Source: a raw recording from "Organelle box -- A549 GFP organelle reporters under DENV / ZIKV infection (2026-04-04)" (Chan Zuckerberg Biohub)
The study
Live A549 human lung adenocarcinoma cells, each well carrying one GFP-tagged organelle marker, were imaged in 3D every 6 hours on a spinning-disk confocal, uninfected or infected with dengue or Zika virus. It is an archive collection; nobody chose this field for what it shows, and it may be uneventful.

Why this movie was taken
It is one of nine fields from the dengue-infected well C5 of the RPL36 line; Zika (C6) and uninfected (C4) wells were filmed alike. Left: GFP-tagged RPL36, a marker for ribosomes. Right: label-free phase of the same field, one plane, reconstructed from brightfield. No channel reports which cells are infected. Five frames, at 0, 6, 12, 18 and 24 h after the first; filming began a few hours after virus was added, dose not given. 0.352 µm per pixel. GFP is a maximum projection that may not span the cells' whole depth, shown reduced in size with gamma 0.7 and fixed contrast; the brightest parts can saturate. No correction for bleaching, drift or focus. Cells can move, divide or detach unseen between frames; fields of one well may overlap and are not independent replicates.

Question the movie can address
What, if anything, changes in the RPL36 signal and in the cells' number, shape and phase appearance over 24 h in the dengue-infected well?

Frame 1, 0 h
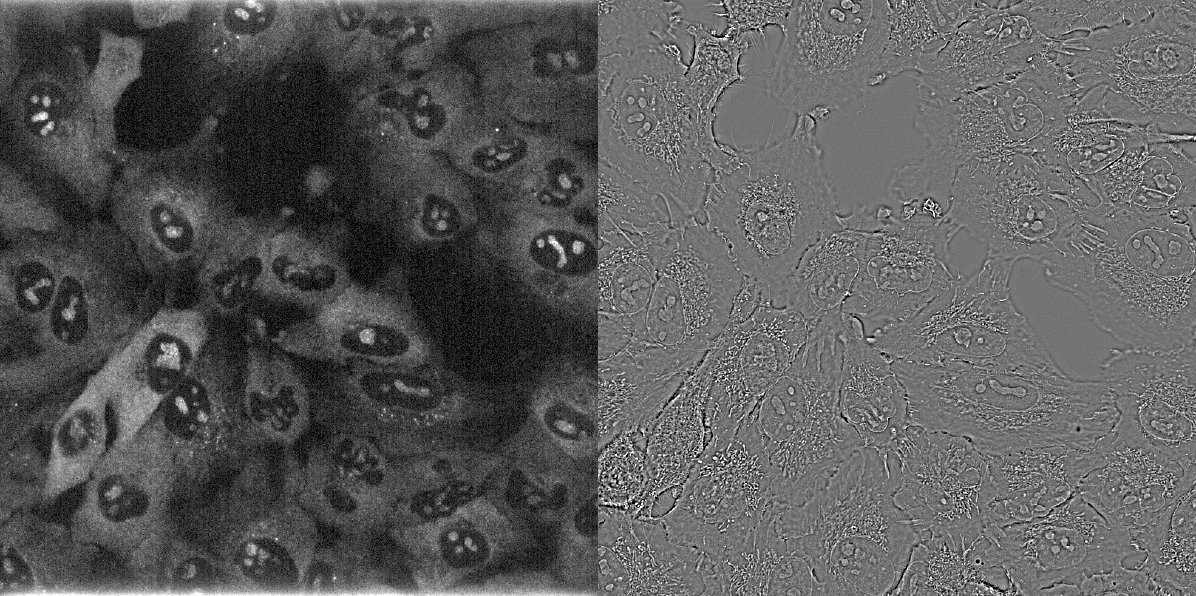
These A549 cells are running the normal ribosome production line, and RPL36-GFP marks its two ends. RPL36, a large-subunit protein, is made in the cytoplasm, imported into the nucleus and built onto pre-rRNA in the nucleolus; finished subunits are exported to translate. Accordingly, most nuclei hold one to several bright nucleoli in a dark nucleoplasm, since RPL36 passes through without accumulating there, surrounded by diffuse cytoplasmic signal from ribosomes, perhaps with some unassembled protein.

Dengue's plus-strand RNA genome must be translated by these same ribosomes at the ER, where the virus also replicates; other work reports that it represses host translation. The movie asks whether ribosome distribution or cell health shifts as infection proceeds.

For now the cells look healthy: flat, spread and attached, with granular organelles around their nuclei and nucleoli visible by phase too, in a layer broken by a few bare gaps. Cells differ already. A slanting, elongated cell or pair carries much more cytoplasmic RPL36 than its neighbours, probably from uneven tag expression, and several nuclei are lobed with dimmer, fragmented nucleoli. Some cells have perinuclear puncta, possibly lysosomal or autofluorescent. Only hours after virus addition, and without an infection marker, none of this variation can be assigned to dengue.

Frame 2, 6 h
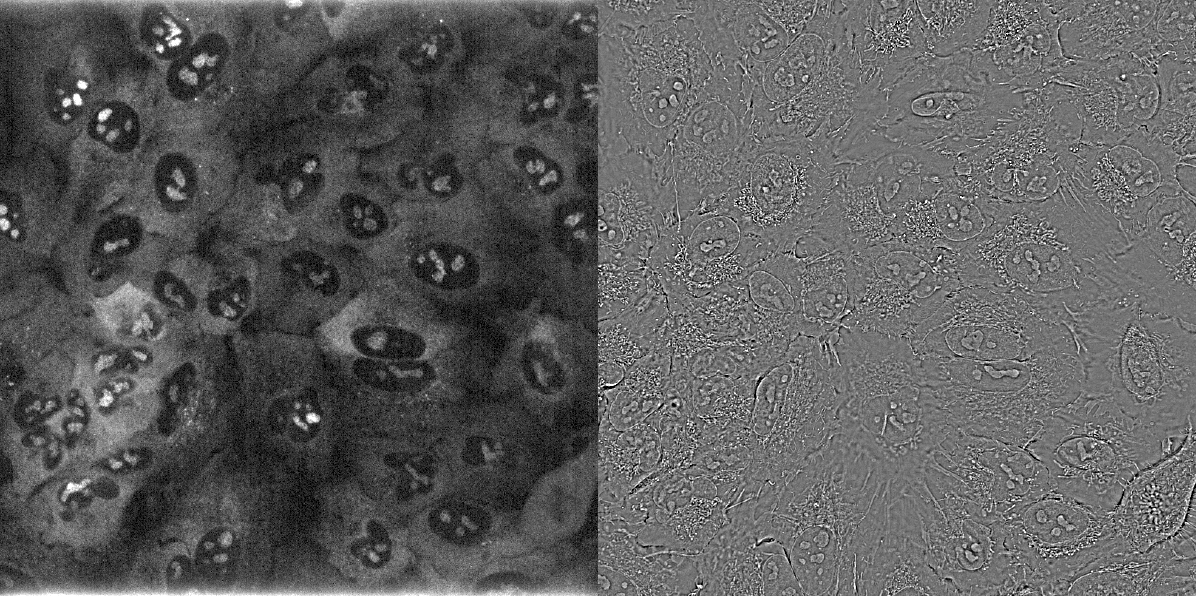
The A549 cells are still proliferating and spreading, and one is caught in mitosis. Near the lower right corner a contracted, thick-edged cell has no nuclear outline and no nucleoli; its RPL36 fills the whole cell evenly except for a dark bar about 5 by 13 µm, which matches a granular bar in phase. This is a metaphase plate seen edge-on: chromosomes exclude ribosomes, and the nucleoli have dissolved because rRNA synthesis stops in mitosis. Fine retraction fibres still tie the cell to the substrate.

The layer has become continuous, with broad, flat lamellae where there was open substrate. Actin-driven crawling at free edges probably did most of this. Nuclei in view rise from about 32 to 46, partly perhaps through division, though cells can also enter unseen from outside.

In interphase cells RPL36 remains in compact nucleoli within dark nucleoplasm and diffusely in the cytoplasm. The bright, elongated cell or pair has given way to a flatter, crowded cluster with moderate cytoplasmic signal. Because it also had strong phase edges at 0 h, its brightness may have partly reflected thickness, not only tag expression as I suggested. No widespread rounding or detachment is evident, which does not exclude early dengue translation and replication.

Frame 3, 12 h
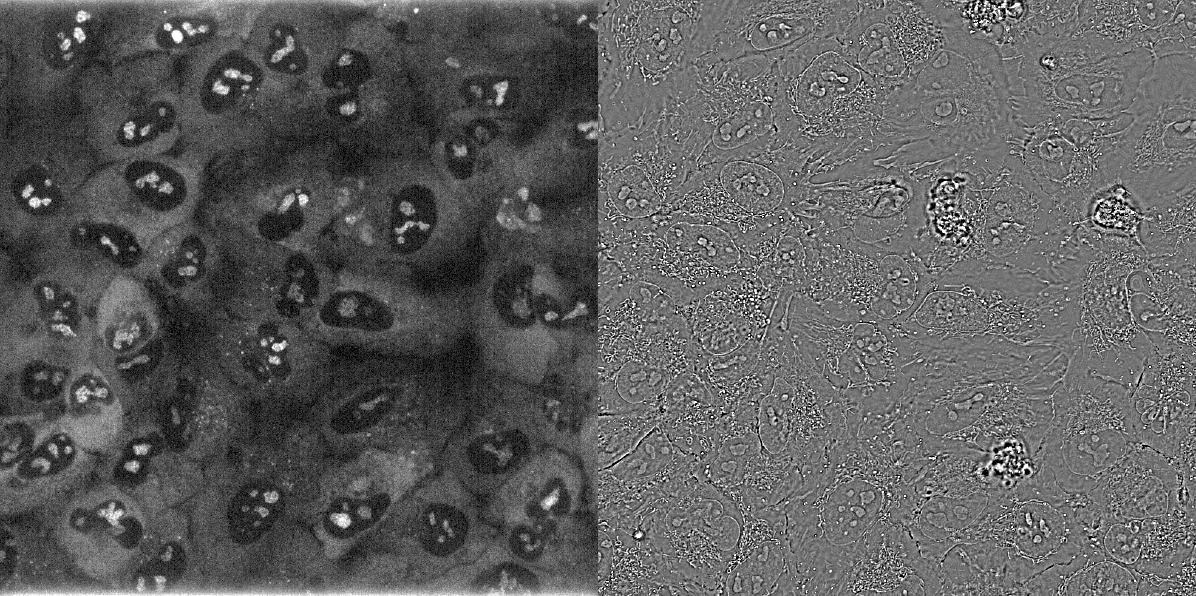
The layer has begun to contain dying or dead cells: phase now shows four compact, strongly refractile granular bodies that were absent at 6 h. Those in the middle and right of the field coincide with irregular RPL36 patches lacking a clear dark nucleus, as expected if cells have shrunk and lost nuclear-cytoplasmic organisation. They are probably apoptotic remnants on or between living cells, but some could have drifted in. Two other fields of this dengue well also show such bodies by now, while three uninfected fields imaged in the same way show none. Ordinary turnover or imaging stress alone therefore explains them less well than an effect of infection, although comparing one well with one other cannot prove the cause.

The surrounding cells remain spread, and their nucleoli stay bright and compact, so there is no layer-wide nucleolar disruption. One lobed nucleus with four bright nucleoli is recognisable at both times, only shifted. The two stacked nuclei have apparently separated, suggesting two motile cells, and the bright cytoplasm beside one has dimmed, perhaps through flattening. Perinuclear puncta persist beside one elongated nucleus and are clearer around some others; lysosomes or autofluorescence remain plausible, and this marker cannot identify them as viral replication sites.

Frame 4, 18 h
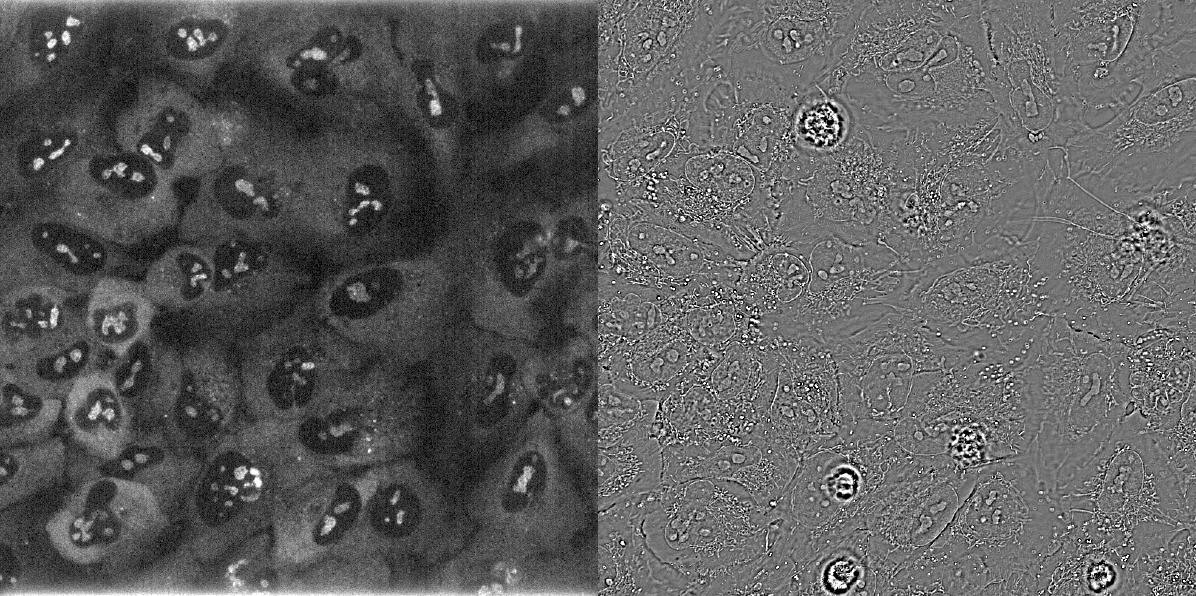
Dead or dying material is accumulating on the layer while the attached cells keep up an ordinary nucleolar organisation. Phase now shows about six refractile bodies, including three small, smooth-rimmed ones near the lower edge. Those three coincide with irregular, bright RPL36 patches; they are smaller than most neighbouring nuclei, which suits shrunken apoptotic remnants better than mitotic cells. Because one overlies a living nucleus, some of that nucleus's apparent nucleolar brightness may come from debris. Bodies shift between frames, so some may be old remnants that moved.

Individual survivors argue against nucleolar collapse: the nucleus with a bead-like nucleolar chain keeps that pattern over six hours, and a large central nucleus has turned but still holds its compact nucleolus. Two small cells on the left remain rich in cytoplasmic RPL36, suggesting stable differences in expression or thickness. Thin processes near the right-hand debris are probably retraction fibres. A row of puncta beside one lower nucleus overlaps a granular body, so adhering or engulfed debris is plausible. Dengue remains only one possible cause of death.

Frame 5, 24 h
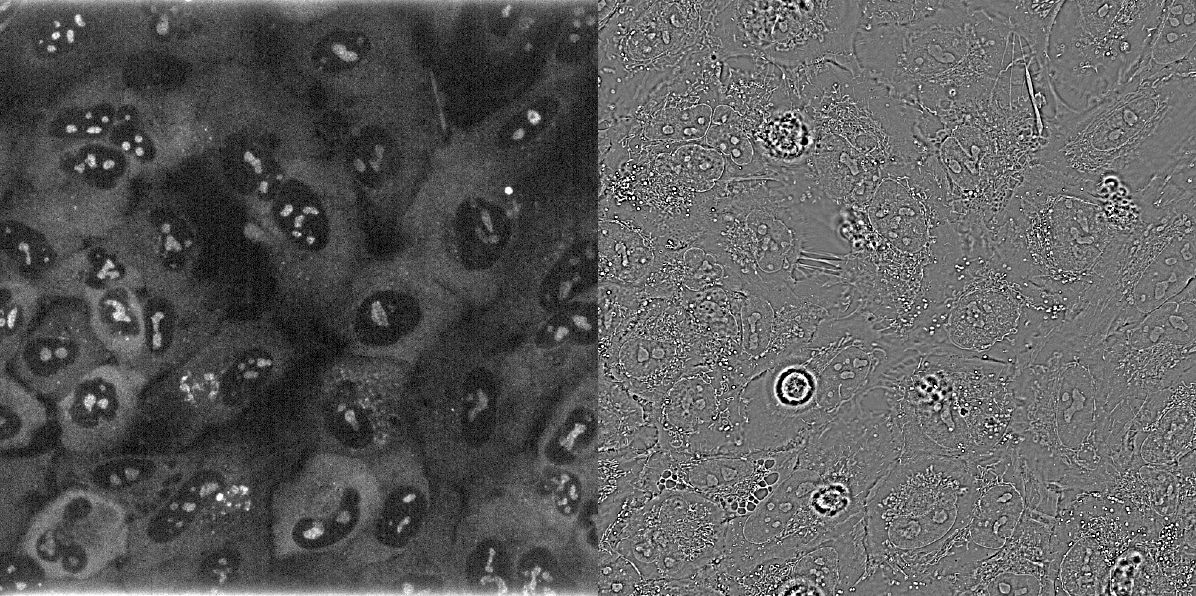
Most surviving cells still keep their nucleoli organised, while dead material and local signs of stress accumulate. Nucleoli remain compact within dark nucleoplasm, including in the large central nucleus, and the two small cells at left keep their RPL36-rich cytoplasm, so neither nucleolar collapse nor uniform ribosome loss has spread through the layer.

Phase now shows about nine refractile or granular bodies. One coincides with a new ring of RPL36 clumps beside an intact nucleus, probably a remnant resting on, or engulfed by, a living cell. Lower down, a bright cluster now lies beside a nucleus with ordinary nucleoli, supporting the 18 h suspicion that debris had inflated its apparent nucleolar brightness.

One lower-left cell has filled the cytoplasm on both sides of its nucleus with sharply bounded, clear vacuoles about 2-5 µm across, which exclude RPL36. Apparently the same cell, with the same two nucleoli, had none at 18 h, so they formed within six hours while its nucleoli stayed intact. They could be swollen endosomes, macropinosomes or dilated ER. A thin area, poor in RPL36, is edged by straight strands, suggesting cells are retracting there.

Another field of this well holds a more heavily vacuolated cell at the same time, and three uninfected fields show no such cell and at most an occasional refractile body. Infection is therefore a stronger candidate than turnover, crowding or imaging stress, but no marker shows that these particular cells are infected.

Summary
RPL36 is made in the cytoplasm, imported into the nucleus and assembled into large ribosomal subunits in nucleoli; the subunits are then exported to translate. RPL36-GFP therefore marks nucleoli and the cytoplasmic ribosome pool, possibly with some unassembled protein. Dengue must use these ribosomes to translate its genome.

At 0 h the A549 cells were spread, with bare gaps between them. By 6 h, crawling and spreading cells had filled the gaps, nuclei in view had risen from about 32 to 46, and one cell was in metaphase, its nucleoli dissolved and its chromosomes a ribosome-free bar. At 12 h four compact, refractile bodies appeared, some with irregular RPL36 patches and no clear dark nucleus, probably apoptotic remnants. There were about six at 18 h and nine at 24 h, some perhaps carried over or drifted in. By 24 h some remnants lay on or inside living cells, one cell had become vacuolated within six hours, and a thin area had strands suggesting retraction. Surviving interphase cells kept compact nucleoli, dark nucleoplasm and diffuse cytoplasmic RPL36 throughout, so nucleolar organisation held, although the rate of ribosome production was not measured.

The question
The movie answers it partly. RPL36 distribution shows no layer-wide change: nucleoli remain compact in interphase cells and are at least as bright relative to nucleoplasm at 24 h as at 0 h, and cytoplasmic signal varies more between cells than over time. Small intensity changes cannot be judged without bleaching or thickness correction. Nuclei in view number about 32, 46, 44, 37 and 40; the later dip is modest and could include cells leaving the field. The clear change is death: refractile bodies are almost absent at 0 and 6 h and present from 12 h on. Two other fields of this well show the same onset, while three uninfected fields keep filling their gaps with at most an occasional body. This favours a dengue effect over turnover or imaging stress. It is not proof, because each condition is a single well, some uninfected fields began sparser, and no infected cell is identified. Intact nucleoli also do not exclude infection or reduced translation: dengue represses host translation at initiation, in A549 cells too (PMC5225315), which need not alter where ribosomes lie.

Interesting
1. Living cells may be engulfing dead neighbours. At 18 and 24 h, RPL36-bright clumps lie beside intact nuclei, and in phase match granular bodies. Contact is fairly clear; uptake is uncertain because GFP is projected. A membrane dye, a pH-sensitive debris label and z-stacks would test it; viral antigen staining would show whether the debris is infected.

2. One lower-left cell gains clustered, clear vacuoles of about 2-5 µm between 18 and 24 h; they exclude ribosomes. A more heavily vacuolated cell is in another field of this well, and none was seen in three uninfected fields. They could be swollen endosomes, macropinosomes or dilated ER; the related Zika virus causes a paraptosis-like vacuolation in human myoblasts (PMC7508361). Vacuolation is clear; its origin and link to dengue are not. Dextran uptake, ER and LAMP1 markers, plus dengue antigen, would separate these.

3. Nucleoli hold their shape while neighbours die. Overexpressed dengue capsid disrupts nucleoli in cultured neurons, whereas the Zika capsid had limited nucleolar effect in proliferating cells (PMC5709411). A549 cells may likewise resist, or the survivors may be uninfected. Dengue antigen with nucleophosmin staining and nascent-rRNA labelling, scored cell by cell, would decide.

